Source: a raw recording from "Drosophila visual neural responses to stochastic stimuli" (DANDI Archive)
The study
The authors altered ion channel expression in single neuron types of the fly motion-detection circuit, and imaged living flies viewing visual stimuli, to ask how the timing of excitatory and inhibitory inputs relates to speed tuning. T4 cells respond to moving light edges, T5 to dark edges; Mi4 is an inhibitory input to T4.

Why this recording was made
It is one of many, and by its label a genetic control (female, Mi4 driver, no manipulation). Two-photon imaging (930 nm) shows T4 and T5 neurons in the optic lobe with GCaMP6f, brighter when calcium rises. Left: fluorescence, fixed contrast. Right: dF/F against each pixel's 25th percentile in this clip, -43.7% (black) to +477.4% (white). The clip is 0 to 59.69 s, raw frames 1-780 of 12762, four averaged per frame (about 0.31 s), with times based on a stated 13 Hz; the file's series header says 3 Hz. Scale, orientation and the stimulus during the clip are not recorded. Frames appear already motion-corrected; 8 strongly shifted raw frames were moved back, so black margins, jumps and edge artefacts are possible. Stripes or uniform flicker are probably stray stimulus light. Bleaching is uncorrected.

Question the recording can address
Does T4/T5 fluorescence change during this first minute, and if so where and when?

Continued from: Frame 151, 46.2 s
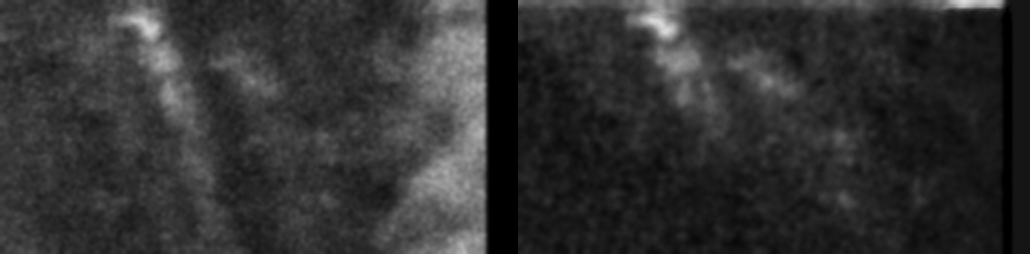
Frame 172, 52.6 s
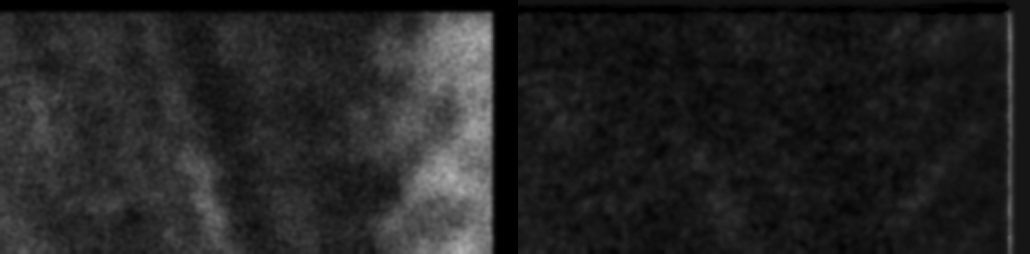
The T4/T5 neurites finish the fourth response, give weak responses elsewhere, then fall silent. By 47.4 s calcium in the band is low, so the edge has probably passed. The two strips nearer the bright mass finish later: their far ends peak at 46.8 to 47.1 s, when the slim strip closest to the mass lights along part of its length. The diffuse strip then holds about half that level until about 50 s, too long for GCaMP6f decay alone, so these cells probably still receive weak excitation.

From about 47.7 s an oblique process, roughly parallel to the band, raises its calcium at the field's border farthest from the bright mass. It is sharper by 49.2 s, with a brighter spot at one end, is strongest near 50 s, and fades by about 52 s. It may belong to another layer with a different preferred direction, but this cannot be tested without the stimulus. As it fades, the half of the band where the fourth wave began gives a weak response, strongest near 51.1 s.

Tissue shift explains the rippled texture from 50.5 to 51.4 s and the line along the bright mass, but the band's rise remains when the shift is allowed for. Near-quiet at 52.6 s again suggests a pause or ineffective motion.

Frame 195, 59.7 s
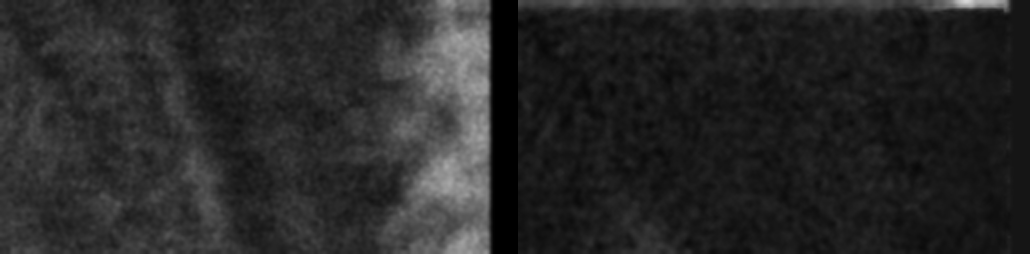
The T4/T5 band gives one more modest, local response before the clip ends. It is near rest until 56.0 s apart from a faint spot at 53.8 s, but by 57.2 s calcium rises in the half where the fourth wave began, with a diffuse signal in the strip on its other side. That stretch is strongest at about 57.5 to 57.8 s. By 58.5 s it is slightly weaker, while the rest of the band has risen to a similar level and a patch is present at the field's border. By 59.7 s only a trace of that patch remains.

The later rise at the band's other end hints at slow progress in the fourth wave's direction, but the signal is too weak and overlapping to call a front. Probably excitation only briefly outruns inhibition, as in the weak response near 36.6 s. The field shifts by 58.5 s, but the rise precedes that.

Over the minute, calcium rises in brief, local episodes, including four strong travelling waves, two in each direction along the strips. The bright mass changes far less, with local gains of up to about 30%. Sequential retinotopic drive is the likeliest cause, but direction tuning and Mi4's role cannot be tested here.

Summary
T4 and T5 neurons detect motion by comparing excitation and inhibition from neighbouring points in visual space. From other work, Mi4 supplies slow inhibition on the null side of T4's dendrite [PMC7069908]. GCaMP6f reports the calcium that enters when their neurites depolarise.

Over this minute the neurites were mostly quiet, apart from brief local responses. Weak activity peaked at 0.6-0.9 s and 8.6-10.5 s. Four strong waves followed, at about 12.3-15.4, 24.6-28, 31.7-34.8 and 43.7-47.1 s. In each, neurites rose in turn along the oblique band and the parallel strips on both sides of it, and calcium fell behind the front. The first two waves ran one way, the last two the other. Weaker responses came near 36.6, 48-52 and 57-58.5 s, and near-silence at about 1.5-8, 17-21 and 38-43.7 s. The last frame is almost at rest.

Probably moving edges depolarised retinotopically ordered columns in turn, opening calcium channels until inhibition and clearance took over. The bright mass changed by at most about 30%, locally, so its brightness is mostly dense expression.

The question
The movie answers this clearly for whether and where fluorescence changes, and partly for when. Fluorescence rises strongly in the oblique band and the strip on its far side from the bright mass (up to about 2 to 4 times baseline), and more weakly in a diffuse and a slim strip nearer the mass. The 15.4, 32.0 and 44.0 s frames show this, against near-rest at 0.0 and 59.7 s. Confined, sequential activation argues against stray light, bleaching or movement as the main cause, although tissue shifts blur some frames. A second control recording with a similar layout, listed under another subject, responds at almost the same times, which points to stimulus drive; a third, with a different view, does not match. Event order is secure, but if the 3 Hz header is correct, every duration is about fourfold longer. Cause, direction tuning, T4 versus T5 and Mi4's role cannot be judged.

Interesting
1. Waves run in opposite directions with different strips dominating. The first two, strongest in the strip beyond the band, ended near the end of the field where the last two, strongest in the band, began. The second control shows the same reversal. These may be neighbouring lobula plate layers, which are known to prefer opposite directions [PMC7069908]. Moderate to high confidence for the reversal, moderate for the layers, since both strips respond to some extent in every wave. Test: present edges in several directions and map tuning per strip.

2. Recovery varies. The band's end took about three seconds after the second wave, but most signal went within about one second after the third. Continued weak input could explain this better than slow clearance, and the second control has a similar tail. Moderate confidence, because different terminals may be involved. Test: image voltage and calcium in the same terminals.

3. The strips nearer the bright mass respond weakly, and the front takes about 2 to 3 s to run along them, against about 1 to 2 s in the band and the strip beyond. All strips are nearly in step at one end of the field; at the other, those nearer the mass lead in the first two waves and lag in the last two. A lead that becomes a lag when direction reverses fits offset receptive fields better than slower cells. Moderate confidence. Test: map receptive fields with small flashed bars, labelling T4 and T5 separately.

